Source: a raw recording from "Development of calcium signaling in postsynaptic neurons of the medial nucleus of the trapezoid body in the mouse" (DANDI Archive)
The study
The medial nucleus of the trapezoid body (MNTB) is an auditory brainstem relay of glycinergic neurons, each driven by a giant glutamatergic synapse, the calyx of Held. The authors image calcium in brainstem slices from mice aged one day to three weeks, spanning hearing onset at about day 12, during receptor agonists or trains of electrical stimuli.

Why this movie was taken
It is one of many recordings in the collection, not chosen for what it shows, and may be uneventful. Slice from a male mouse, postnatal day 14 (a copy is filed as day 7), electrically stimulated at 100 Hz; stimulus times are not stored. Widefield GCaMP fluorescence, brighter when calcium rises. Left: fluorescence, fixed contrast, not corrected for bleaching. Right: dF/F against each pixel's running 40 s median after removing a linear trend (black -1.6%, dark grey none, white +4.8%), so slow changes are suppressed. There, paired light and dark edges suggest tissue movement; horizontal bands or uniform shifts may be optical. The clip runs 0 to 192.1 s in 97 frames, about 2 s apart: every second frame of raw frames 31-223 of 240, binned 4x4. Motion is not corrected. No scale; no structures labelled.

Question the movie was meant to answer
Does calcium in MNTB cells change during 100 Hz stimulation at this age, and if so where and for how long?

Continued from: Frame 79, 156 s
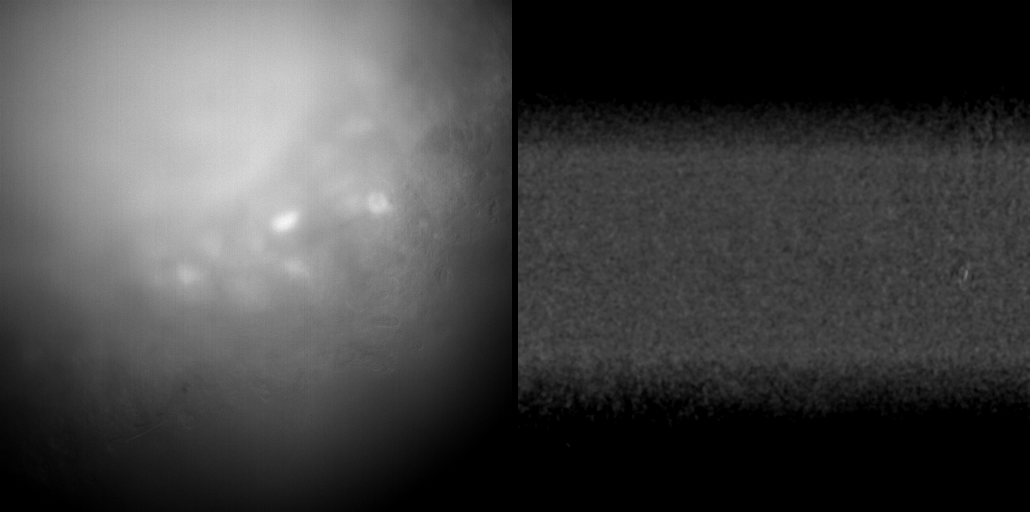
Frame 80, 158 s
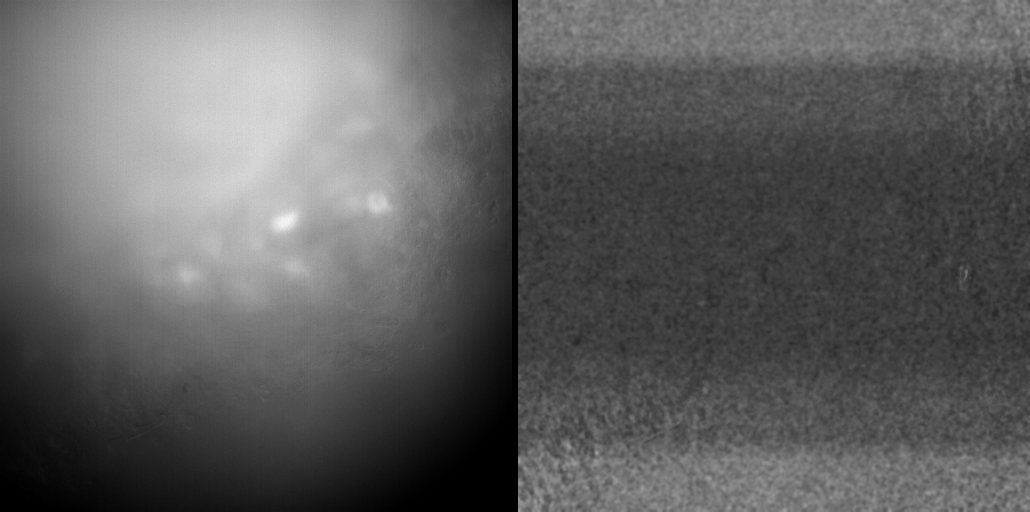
The MNTB neurons stay quiet between 156 and 158 s: none of the sharply visible somata fills with signal in dF/F or gains paired edges, and their raw fluorescence looks unchanged. They lie in the middle zone, which remains near its median, so a strong somatic calcium rise should still be visible. A weak or well-buffered one could be missed.

The large change is in both margins, which swing from more than 1.6% below the median to clearly above it. Calcium entry would follow cells or fibre tracts, not straight bands spanning labelled and unlabelled tissue alike. Lamp flicker interacting with line-by-line camera readout is a plausible cause.

The dim tissue at the far end of the cell group again shows mottling and the thin, fibre-like line, while a tiny outlined structure persists in the textured tissue. Both fit slight local movement, with nothing to tie it to stimulation.

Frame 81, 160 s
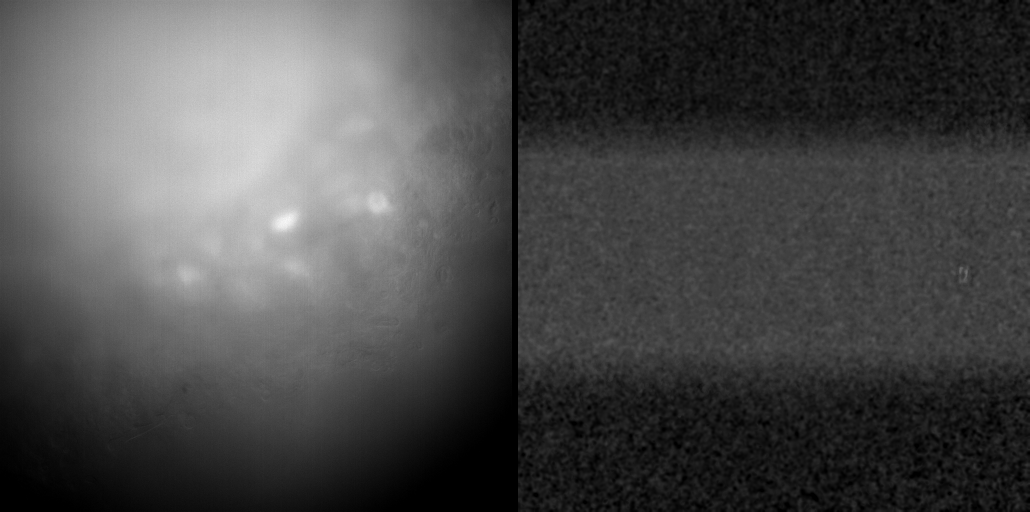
The MNTB neurons still show no calcium response at 160 s. All the sharply visible somata lie in the middle zone, which lightens slightly and evenly in dF/F. None stands out from its surroundings or gains paired edges, and their raw fluorescence and position hold. A strong synaptically driven calcium load would fill the labelled cell bodies rather than lift cells and background alike. This says little about small or brief transients, or about whether the train was running.

Both margins fall back to about 1.1% below their median, so they have gone low, high and low again over 4 s. This alternation strengthens the case for lamp flicker interacting with camera readout. The dim tissue at the far end of the cell group lies in the darkened zone but is not beyond the display limit, and its mottling and fibre-like line are no longer visible. Its position has also stopped changing, so the slow creep there has probably paused. The tiny outlined structure persists but looks smaller, fitting slight local movement.

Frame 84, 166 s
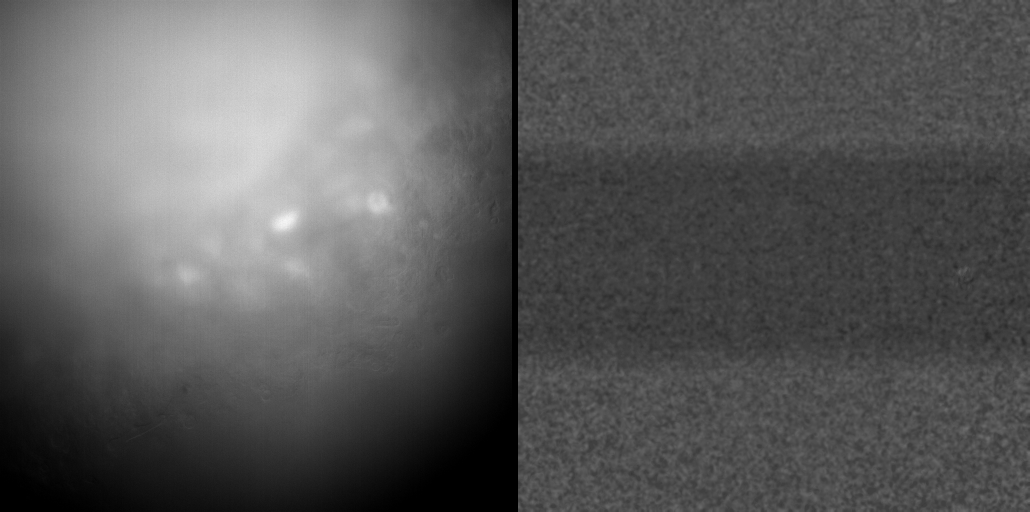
The MNTB neurons remain quiet from 160 to 166 s: no sharply visible soma fills with signal or gains paired edges in dF/F, and their raw fluorescence and position hold. After creeping slowly back until about 156 s, the cells are now still, so strong somatic calcium loading lasting several seconds is unlikely in this stretch. Rises that are weak, or cleared between frames, remain possible, as do undriven cells or an absent train.

The margins rise to near their median at 162 s, fall below it at 164 s and end above it at 166 s, again cutting straight across labelled and unlabelled tissue, so this is optical rather than calcium. The lifted margins make the dim far-end tissue easy to read: it shows neither mottling nor the fibre-like line in dF/F, and neither blurred profile that brightened earlier does so again. The far-end tissue keeps its place, so movement there has paused, and the tiny outlined structure is also fading.

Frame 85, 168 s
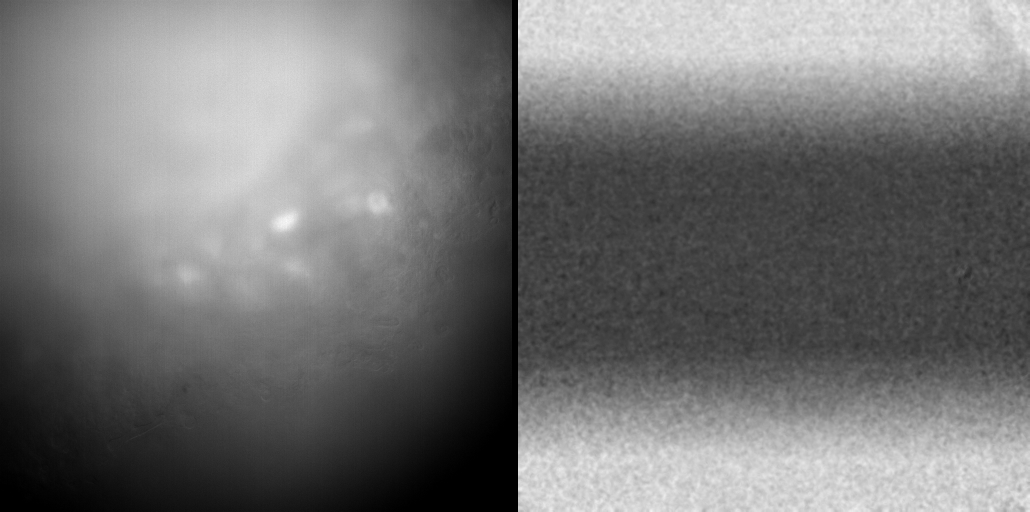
The MNTB neurons still show no calcium response at 168 s. All the sharply visible somata lie in the middle zone, which stays near its median in dF/F; none fills with signal or gains paired edges, and their raw fluorescence and position hold. A strong calcium load there should have been plain, though a weak or brief one could be missed.

The margins jump to roughly 4% above their median, the largest positive swing so far. The bright glow and the dim far-end tissue rise by similar fractions, although their baseline fluorescence differs greatly. Synaptic calcium entry would not do this, and added stray light would favour the dim tissue, so a proportional change in lamp output or exposure fits best.

One slanting streak in the outer corner of the textured tissue rises less than its surroundings. Local movement or passing material is likelier than a fall in calcium, but one frame cannot decide.

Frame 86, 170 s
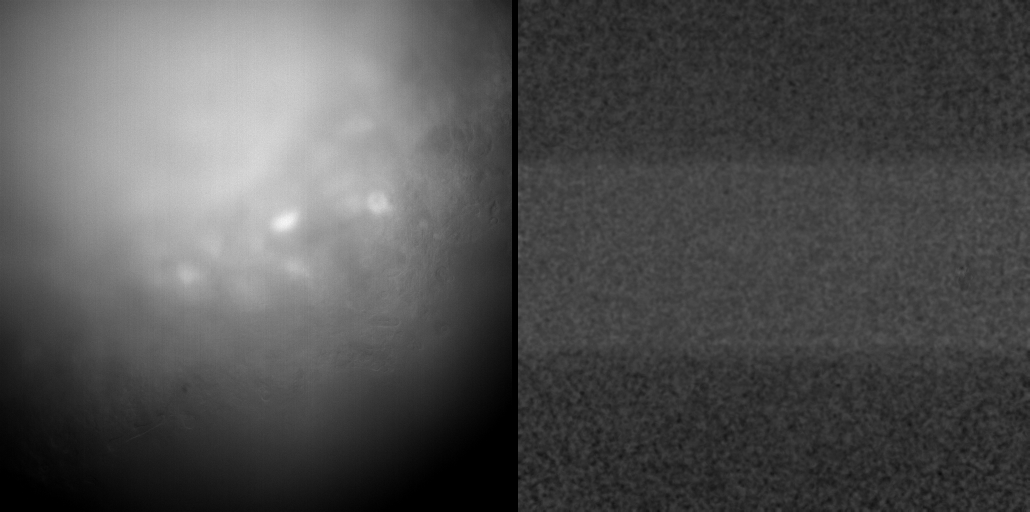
The MNTB neurons show no calcium response between 168 and 170 s. None of the sharply visible somata fills with signal in dF/F or gains paired edges, and their raw fluorescence and position hold. The middle zone containing them lies only slightly and evenly above its median, as cells and background would together under a small light change. A strong, lasting somatic calcium load should stand out here, though a weak or brief one might not.

The margins drop from about 4% above their median to slightly below it, with straight borders crossing labelled and unlabelled tissue, so the swing remains optical. Because they are no longer saturating the contrast, the dim far-end tissue is readable again, and neither blurred candidate for calcium entry recurs there or near the textured tissue. The slanting streak in the outer corner has gone within one frame, which favours passing material or brief local movement over a calcium change, without proving it.

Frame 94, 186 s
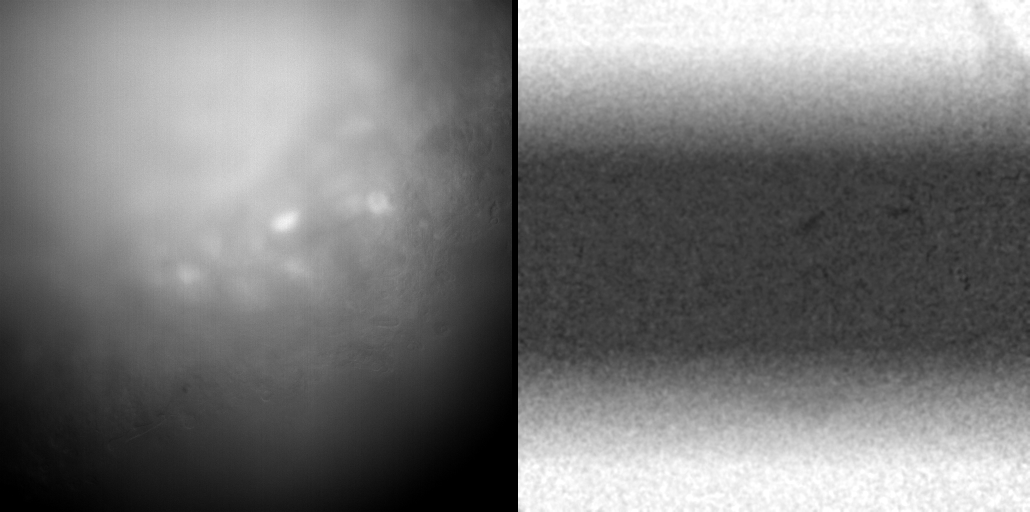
The MNTB neurons show no calcium rise, and the slice stays in place; instead the sharp somata begin to lose a little contrast. At 178 to 180 s the whole field lies close to its median, so a strong, lasting somatic response should stand out, but none does. By 180 s a faint dark streak lies along the brightest cell, and at 186 s it is clearer, with a second on the cell nearest the textured tissue. Both favour the flank away from the broad glow and are only about half a percent deep. The cells have not shifted sideways by any amount that would produce this, while the three brightest sharp somata have been dimming slowly against their surroundings by a few tenths of a percent. A slight change of focus or uneven bleaching fits best. Loss of calcium should darken whole somata rather than one flank.

At 186 s the margins swing to about 4.6% above their median, another optical change, while the cells stay readable between them. The slanting streak in the outer corner returns with this swing, as at 168 s, so a fixed structure that scales differently with the light is likelier than the passing material I suggested.

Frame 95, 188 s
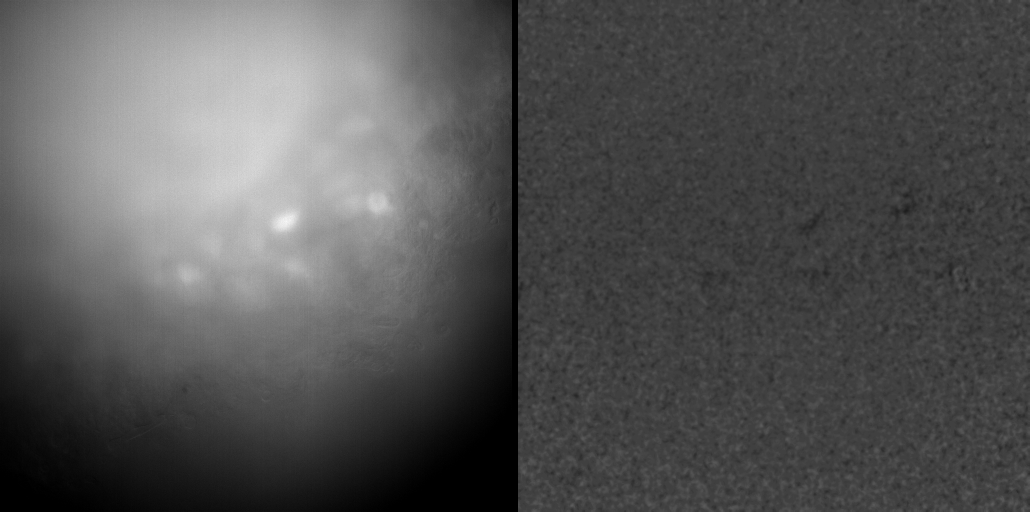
The MNTB neurons still show no calcium rise; instead, parts of the labelled somata remain faintly darker than their surroundings at 188 s. The streaks persist on the brightest cell and the one nearest the textured tissue, where the mark becomes patchier, and weak dark traces now lie at the two dimmer cells as well. On the two brighter cells the darkening still favours the flank away from the broad glow and leaves the centre of the soma level with its surroundings. A fall in resting calcium should dim the whole cell body, so it fits poorly. The slice has not shifted measurably sideways, which leaves slight defocus or uneven bleaching as the likeliest causes; the small outlined structure, clearer again in the textured tissue, suggests that focus or local movement plays a part.

The margins return close to their median within 2 s, so the whole field is readable and a strong somatic response should show anywhere. The outer slanting streak vanishes with the swing, supporting a fixed structure.

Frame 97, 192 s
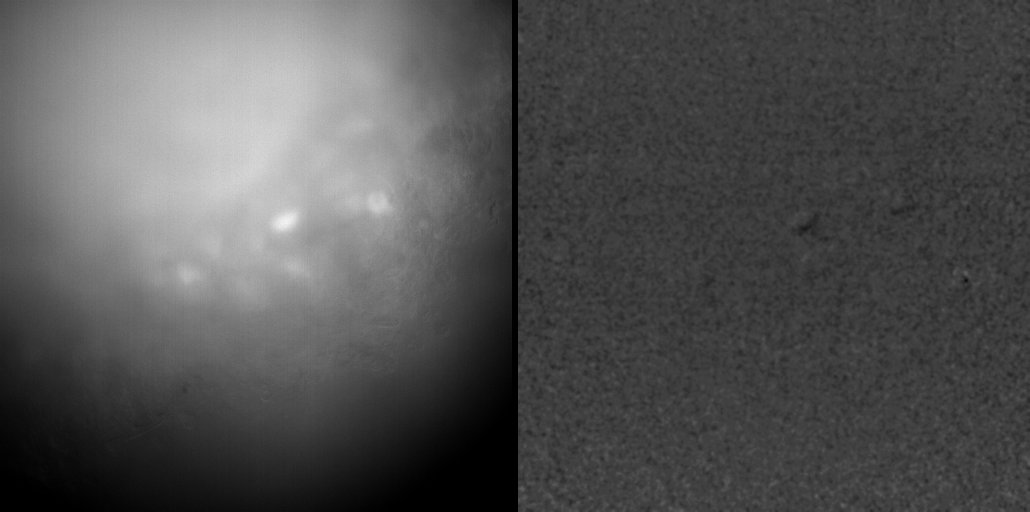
The MNTB neurons end the clip without a detectable calcium rise in the sharp cell bodies. Between 188 and 192 s, the dark streak on the brightest cell becomes broader, with a faint light trace on its glow-facing side. On the cell nearest the textured tissue, the patchy mark narrows to a line along the border away from the glow. The weak traces at the two dimmer cells largely fade, making a shared fall in resting calcium less likely. The cells keep their place to within a fraction of a percent of their length, so slight refocusing or uneven bleaching explains the marks better than a sideways shift. The small outlined structure condenses to a dark dot with a light rim, which also fits refocusing or very local movement.

Overall, no sharply visible soma gives a convincing, lasting response in this clip. The one probable evoked event is the graded brightening at 114 to 120 s, with its two blurred spots. Strong calcium clearance at day 14 could explain the quiet somata, but unknown stimulus timing, undriven or unhealthy cells and missed brief transients prevent that conclusion.

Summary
Each MNTB principal neuron is driven by a calyx of Held. From other work, its glutamate opens AMPA and NMDA receptors, spikes open voltage-gated calcium channels, and buffers, pumps and mitochondria clear the calcium. GCaMP brightens when entry outruns clearance.

Here, four or so sharp labelled somata stayed without a convincing rise from 0 to 192 s. The tissue around them probably did respond once. At 114 s, fluorescence rose within 2 s, most strongly at the edge beyond the dim far end of the cell group and less across the glow, while two blurred profiles brightened in place. The rise held to 118 s, was decaying at 120 s and was gone by about 124 s. A jolt followed its onset, between 114 and 116 s, and left the cells in a new position and probably a new focal depth. Earlier jumps at 28, 32, 52 and 70 s came without such a rise; the first three largely reversed, the last only partly. After the response the tissue crept partly back until about 156 s and then stayed in place. Other field-wide dips and full-width swings scaled with brightness or crossed labelled and unlabelled tissue alike, and were optical.

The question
Probably yes, but not in the cells that can be seen clearly. The graded rise at 114 to 120 s is the best candidate for a response to the train. It was about 5% of the estimated signal near the edge and under 2% in the glow at onset; the two blurred spots exceeded their surroundings by about 1%. It lasted about 6 to 10 s. It does not scale with local brightness as the lamp-like changes do, it began before the jolt, and recordings from other slices given trains, at days 7 and 14, show the same edge-weighted rise with movement about every 60 s. The signal could lie in fibres, neuropil, glia or deeper neurons near the electrode, and tissue autofluorescence may contribute.

The three brightest sharp somata gained no more than unlabelled-looking tissue. Their quiet is most secure at 144 to 154 s and 160 to 166 s, when they were readable, but whether a train ran then is unknown. Stimulus times are not stored, about 2 s sampling can miss brief transients, and the jolt disturbs the somata during the key seconds. The movie therefore cannot show that 100 Hz stimulation fails to raise somatic calcium at this age. In another recording from the same animal, applied NMDA raised GCaMP in many cells over minutes, so the indicator can report a large load.

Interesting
1. The cell nearest the textured tissue shows only a faintly darker centre before 114 s and a clearer bright rim from 116 s. Refocusing may have revealed a nucleus that excludes GCaMP, a common sign of a healthy cell. The evenly bright neighbour could be overexpressing or injured; in neonatal cortical slices, GCaMP-filled neurons did not join evoked activity (PMC11232372). Confidence is low to moderate. Confocal stacks with nuclear and viability dyes, plus an agonist challenge, would test this.

2. The response was graded from one edge and appeared in blurred rather than sharp cells. Calcium may have risen mainly near the electrode and in deeper, healthier tissue. Confidence is moderate that it was evoked and low as to which cells made it. Timed stimuli, faster two-photon imaging with a calcium-insensitive red marker, and glutamate receptor or sodium channel blockers would separate these.

3. The tissue deformed just after the rise began, most at the far end, and crept partly back over some 40 s. Swelling of active neurons and glia, known in stimulated slices (PMC3585794), is possible, as is mechanical disturbance by the electrode or bath; the earlier jumps without a rise show that disturbance also happens alone. Repeated stimulated and unstimulated trials with depth tracking would distinguish them.

